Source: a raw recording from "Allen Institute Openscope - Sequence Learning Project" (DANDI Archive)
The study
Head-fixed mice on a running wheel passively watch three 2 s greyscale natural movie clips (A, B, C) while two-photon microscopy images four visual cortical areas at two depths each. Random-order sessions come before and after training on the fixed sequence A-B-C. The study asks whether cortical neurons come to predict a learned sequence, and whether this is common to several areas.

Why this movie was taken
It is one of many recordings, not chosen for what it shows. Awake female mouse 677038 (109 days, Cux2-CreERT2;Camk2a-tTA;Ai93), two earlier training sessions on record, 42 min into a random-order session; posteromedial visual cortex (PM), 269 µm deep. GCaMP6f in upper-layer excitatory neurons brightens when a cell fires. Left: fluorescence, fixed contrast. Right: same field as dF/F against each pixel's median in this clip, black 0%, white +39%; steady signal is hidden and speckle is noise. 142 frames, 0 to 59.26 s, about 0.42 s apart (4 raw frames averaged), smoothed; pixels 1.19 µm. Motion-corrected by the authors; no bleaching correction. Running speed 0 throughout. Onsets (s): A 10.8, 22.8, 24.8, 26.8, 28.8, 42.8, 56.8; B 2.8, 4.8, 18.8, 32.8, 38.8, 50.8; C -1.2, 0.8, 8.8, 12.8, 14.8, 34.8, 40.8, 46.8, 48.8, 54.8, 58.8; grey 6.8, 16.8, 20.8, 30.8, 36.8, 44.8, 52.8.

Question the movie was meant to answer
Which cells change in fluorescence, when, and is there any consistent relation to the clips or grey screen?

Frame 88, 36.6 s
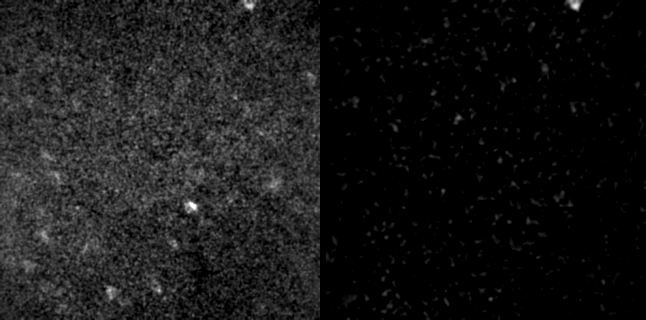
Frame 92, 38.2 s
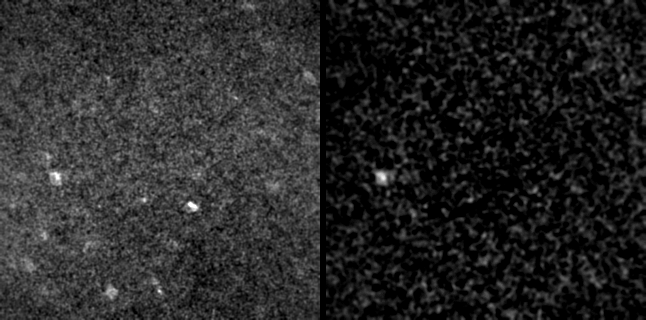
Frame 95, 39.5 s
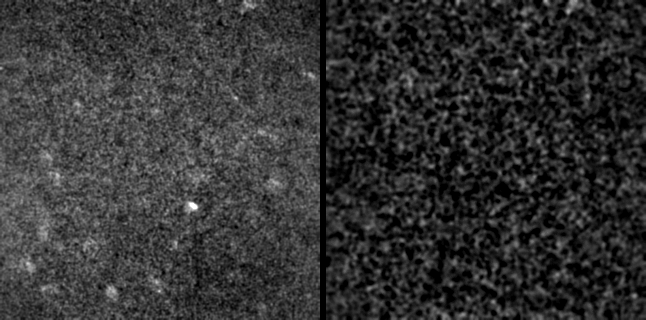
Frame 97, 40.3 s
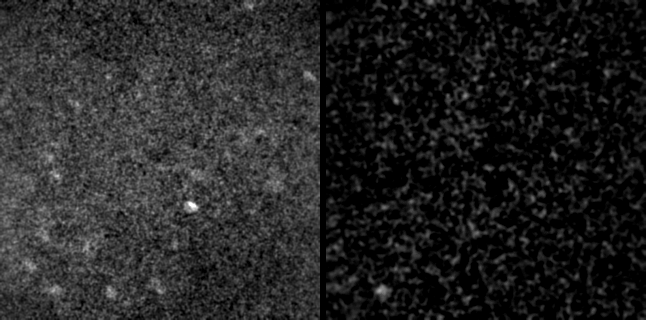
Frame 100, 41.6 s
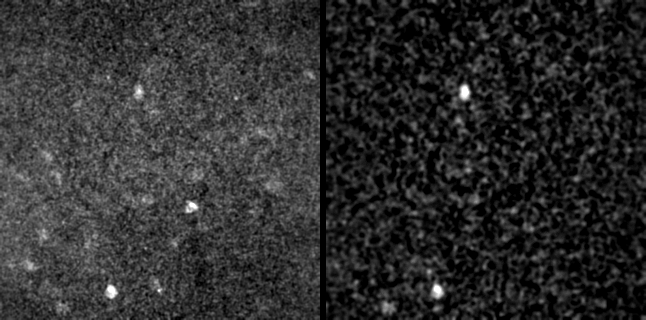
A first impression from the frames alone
The same three cells fire in the same order in the only two B-to-C trials. Of ten C onsets in the clip, only those at 34.8 and 40.8 s directly follow B, the trained A-B-C transition. In both, the compact cell rises at about 0.4 to 0.5 s, the upper left-edge cell at 1.2 to 1.3 s (faintly the first time), and the top-edge cell at 1.6 to 1.8 s (36.6, 42.4 s). The notes dropped the top-edge cell because it was silent late in other C trials, but those follow grey, A or C. It also brightens during both preceding B clips (34.0, weakly 39.5 s). Inference: C may recruit a different ordered set of cells when B comes before it. Confounds: only two trials, 6 s apart, so one slow excitable period could explain both; the grouping was made after seeing the data; the compact cell also fires in C after grey.

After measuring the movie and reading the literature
Ordered cell trio in clip C; B not required
Three visual-cortex cells lit up in the same order in the only two showings of clip C that followed clip B, but in another recording of the same mouse the matched counterpart of one of them also fired late in clip C once after grey and once after clip A, so B is not strictly required, though a milder influence of B has not been ruled out.

What is missing comes first: the full session, a pre-training random session, and any pupil or eye record. With two B-to-C trials, preference for B and slow excitability cannot be separated inside this clip.

The first reader's description holds. In the two presentations of clip C that followed B (34.8 and 40.8 s), a small central cell rose about 0.5 s into C, a dim soma at the upper left at 1.2-1.3 s, and a soma cut by the top edge peaked at 1.6-1.8 s. The latter two were silent in the seven other complete C presentations. Frames average 0.42 s, so the order of the last two rests on one frame. The field did not move. The glow at 34.0 s is a neighbour.

The interpretation is that C recruits a different ordered set after B. Cell by cell, it does not hold as a requirement. The compact cell also fires in two of three C presentations after grey, and in A. The edge cell registers within 2 px onto a soma in rec_16014675, same mouse, three days earlier, which fires late in C once after B, once after A and in one of three presentations after grey. The top cell is cut in the other movies, but the visible rim would have sufficed: the same rim here detects both events (z 7.0 and 15.6). It was silent in one of one B-to-C presentation there and ten of ten in training. The edge site was also silent in ten of ten training transitions, while the compact cell, which shows that the training field is the same, answered about half.

Measurements against my reading: pooled over the two random-order movies, the edge cell responded in 3 of 3 presentations after B and 2 of 12 otherwise (P 0.022, chosen afterwards). Two of the four cells active in exactly two C presentations fell on the B pair (P about 0.03 allowing for activity). In another mouse the single B-to-C presentation had 5 of 47 cells active in it alone, against 0-2 elsewhere. A weaker influence of B therefore stays open.

The order itself needs no memory: cells tuned to different instants of a 2 s movie always fire in that order when they fire (inference). Slow excitability or chance may have chosen these two neighbouring presentations; the second was the most active C of the minute, 8 of 26 cells against 2-3. That cause is inferred, not tested, and I claim it for these three cells only.

Time-locked but unstable movie responses are known in mouse V1 (PMC8397750; PMC8397766), as are training and context effects. No paper from this dandiset was found.

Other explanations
1. Preference (not requirement) for B, as ordinary short-term history or adaptation: about 10%. For: edge cell 3 of 3 against 2 of 12. Against: edge and top each 0 of 10 in training B-to-C, with top 0 of 1 in rec_16014675.
2. Learned B-to-C transition ensemble: about 5%. Same evidence for; against it the edge cell after grey and A. The training movie is mid-training (repeats 214-224 of the first session), so silence there limits but does not exclude later learning; no pre-training random movie was available.
3. Motion, focus, averaging or display artefact: under 2%. Drift zero; events local, multi-frame and present in the left panel. Averaging limits timing only.
4. Wrong cell match across days: about 5-10% for the edge cell (predicted place within 2 px; local correlation 0.56 against 0.31; nominal depth 2 um different), more for the top cell, whose rim has two or three close neighbours. For training the edge site matches locally at 0.88, but the silent edge cell there has no positive control of its own. A wrong match leaves rivals 1 and 2 untested, not supported.

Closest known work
PMC8397750 (opened, passages), nearest: mouse V1 neurons answer natural movies with sparse episodes precise in time but unstable in gain across weeks. Same kind: a fixed moment in the clip, variable strength. Differs: V1, longer movie, no comparison by preceding clip. Left as new: nothing established; only the untested possibility of a B preference in PM.
PMC8397766 (opened): V1 movie responses gain and lose peaks across sessions; trial-to-trial variability noted.
PMC10849505 (opened): V1 L2/3 during ABCD grating training; elevated activity at omission, sparser representation, no significant substitution error. Nearest to the first reader's idea; differs in area and stimuli.
PMC12803279 (opened): local and global context shape V1 responses in an oddball design.
PMC10212951 (abstract only): stimulus-specific rank order of responses in monkey visual cortex.
PMC2785877 (abstract only): fading memory of earlier stimuli in cat V1.

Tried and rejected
Drift and duplicates: none. 34.0 s top brightening as the same cell: rejected by centroid. Circular shift of the two event slots: only 1 of 31 shifts (the true one) gives B-to-C twice, 5 of 31 put both on C; this favours the first reader slightly but cannot separate history from state with one pair of trials. Any-pair count: B-to-C has two exclusive ROIs, every other pair at most one. Compact cell in rec_16014675: no soma at the predicted place and poor local registration, not tested. My earlier treatment of the top cell as untestable in the other movies was replaced by the rim control. In rec_16014675 the top rim reaches z 8.7 late in C after A and 4.8 after C, but identity there is tentative and it is not used as a response of the same cell.

